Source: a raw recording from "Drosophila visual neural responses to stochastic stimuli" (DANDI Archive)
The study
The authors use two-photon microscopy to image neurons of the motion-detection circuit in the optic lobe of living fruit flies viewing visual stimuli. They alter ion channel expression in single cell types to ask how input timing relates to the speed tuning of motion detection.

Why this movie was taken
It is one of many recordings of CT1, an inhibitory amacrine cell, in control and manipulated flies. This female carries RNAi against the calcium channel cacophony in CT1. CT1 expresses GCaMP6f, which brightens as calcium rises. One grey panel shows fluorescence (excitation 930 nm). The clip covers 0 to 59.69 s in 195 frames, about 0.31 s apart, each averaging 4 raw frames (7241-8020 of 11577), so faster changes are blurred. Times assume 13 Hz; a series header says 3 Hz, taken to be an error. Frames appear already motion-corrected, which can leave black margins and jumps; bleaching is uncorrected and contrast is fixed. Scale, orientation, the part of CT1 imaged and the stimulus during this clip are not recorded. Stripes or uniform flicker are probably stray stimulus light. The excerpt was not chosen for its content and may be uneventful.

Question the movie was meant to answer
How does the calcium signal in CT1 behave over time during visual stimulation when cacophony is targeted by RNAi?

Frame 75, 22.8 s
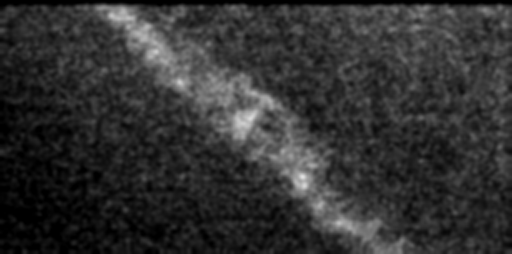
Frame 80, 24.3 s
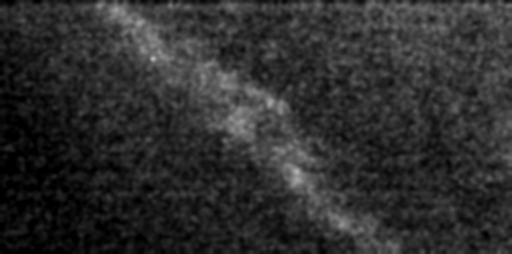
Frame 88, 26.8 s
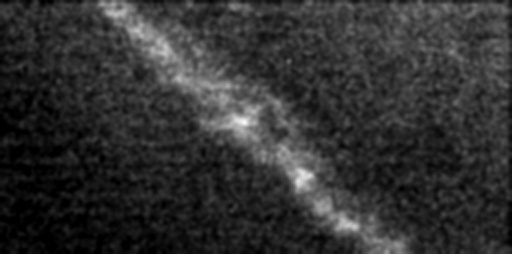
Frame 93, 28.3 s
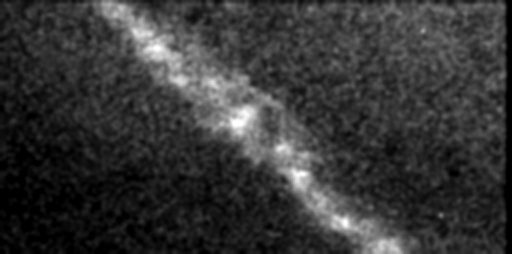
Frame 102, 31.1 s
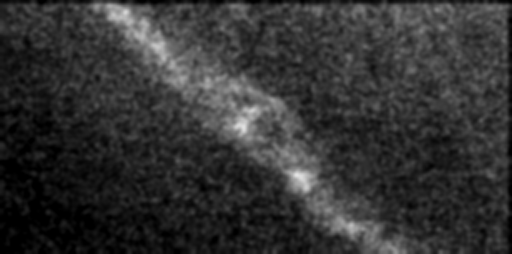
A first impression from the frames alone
Arbor dims when the tissue is displaced to one side, but can recover before the tissue returns. Seen in frames: in most sampled low frames (13.2, 13.5, 16.9, 22.8, 25.5, 39.4, 47.1, 53.2, 54.5 s) the compact spot lies shifted the same way in the fixed close-up window. In many plateau frames (1.5, 3.4, 11.7, 18.5, 30.5, 37.2, 38.5 s) it lies the other way. The shift appears with the falls at 22.2-22.8 and 52.6-53.2 s. The link is not strict: at 39.1 s the signal is already lower before the shift, at 24.3 s it is low without it, and at 35.7, 42.5 and 56.0 s it is strong while the tissue is still displaced. The earlier notes mention shifts but not this common direction or the difference on the way back. Inference: a fixed geometric defocus should give one brightness for each position. Dimming that ends before the displacement does would suit a movement bout or internal state that lowers CT1 calcium. A hidden depth change with its own time course could give the same pattern.

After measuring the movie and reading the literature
Dimming tracks image shift; lost focus suspected, unproven
In one fly the imaged neuron dims by up to half mostly when its picture sits slightly to one side; the brain slipping out of the imaging plane is the likeliest cause, but a real fall in calcium cannot be ruled out.

The test that would settle this, a calcium-insensitive marker or z-stack with behaviour video, cannot be run here. What follows is one fly, one minute and seven dips.

CT1 is one large inhibitory cell whose arbor crosses this field as an oblique band. In this cacophony-RNAi fly the band dims repeatedly, by up to about half. The first reader noticed it then sits to one side, and proposed a movement bout or internal state that lowers calcium.

The sideways link is real. Position and signal correlate at -0.50. None of 39 frames displaced far left is dim, against 25 of 51 displaced right, and all 7 dips sit further right than just before. The link is directional only: displacement size is no greater in dips, and right-shifted frames away from dips are bright.

The claim that signal recovers before the tissue does is not upheld. At equal brightness, position is similar falling and rising, and lag tests give p=0.39 and 0.11. Part of the displacement also belongs to the stored registration, since content moves with the black margin. Four-frame averaging hides anything faster.

The dimming has a fixed shape. The lower arbor loses most and one strand least; pixels chosen from two dips behave alike in 5 of 5 others. A tilted sheet leaving the plane would do this. Another RNAi fly shows an apparent case: the arbor nearly vanishes during a large shift while a nearby spot persists.

My further test weakened that reading. The same map holds for small fluctuations outside dips, and one component carries 82% of the variation, as a single calcium signal over unequal compartments would also give. A nearly still control also changes pattern when it dims. Unchanged fine contrast does not help, because it stayed unchanged in the apparent plane-change fly too. I therefore put depth movement at about 50%.

The stimulus is a serious rival. Stray-light stripes reveal roughly 5 s epochs every 10 s. The longest dip fills one, but two epochs lack deep dips and several dips fall outside.

Dips accompany large displacements in 2 of 5 other movies, both RNAi, and clearly in none of 3 controls; the signed link repeats in none. With so few flies this says nothing about cacophony.

False calcium signals from z-motion are known, most closely in PMC7318612. The source paper was unavailable. This is a caution about one recording, not a finding about CT1.

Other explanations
1. Stimulus-driven fall in CT1 calcium, with stray light or dimness biasing registration, about 25%.
FOR: stripes reveal epochs at about 2-7, 12-17, 22-27, 32-37, 42-47, 52-57 s; the longest dip fills one; low frames are 26% of striped against 11% of unstriped time, not tested for significance; control 15983417 shows about 10 s signal cycles by eye; autocorrelation has a modest peak near 7.4 s (0.28).
AGAINST: epochs 2-7 and 42-47 s have no deep dip; dips at 31-32 and 39.4-40.6 s, and most of 47.1-47.7 s, fall outside; the link survives within striped (-0.50) and unstriped (-0.41) time; flicker does not predict unstriped signal (p=0.71). Stimulus identity is not stored.

2. Movement bout or internal state lowers CT1 calcium (first reader), about 12%.
FOR: fixed map and single component fit a calcium signal; movement could cause both.
AGAINST: hysteresis, its main support, is not significant; no behaviour record.

3. Other, including registration bias driven by dimming of unknown cause, about 13%.
FOR: applied margin near zero in dips; lag sign. Could not be tested without the raw frames and the registration code.

Excluded as causes: in-plane displacement alone (equal displacement without dimming) and bleaching (signal recovers).

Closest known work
Nearest: PMC7318612 (passages read): z-motion of a few microns during locomotion makes synaptic boutons brighten or dim and mimics calcium signals. Same suspected artefact; differs in mouse cortex, with measured z and a structural channel. What is left here is only one more suspected instance, in a fly CT1 recording, without that proof.
- PMC9518861 (passages read): activity-independent fluorophores fluctuate with movement in worms; gives the two-colour control missing here.
- PMC12214772 (passages read): brain motion gives spatially uneven intensity changes in fly larvae, even from calcium-insensitive protein.
- PMC9651947 (passages read): walking suppresses some visual glomeruli in adult flies, with red-channel control; nearest to the biological reading, but other cells and evoked gain.
- PMC8371135 (passages read): CT1 carries ON information to T5; passages seen show no CT1 state effect.

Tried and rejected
- Raw tissue position from stored position plus margin: unreliable, margins only on right and top.
- Left-edge replication: no evidence of padding.
- Luminance kernel: nothing in unstriped epochs; weak r=0.30 in striped epochs, not tested.
- Fine contrast as focus test: unchanged here, but also unchanged in the apparent plane-change fly, so uninformative.
- Pattern change as a marker of depth movement: also present in a still control.
- Background as focus gauge: unchanged.
- Segment timing: peaks at zero lag.
- Searches for CT1 state modulation: nothing direct.

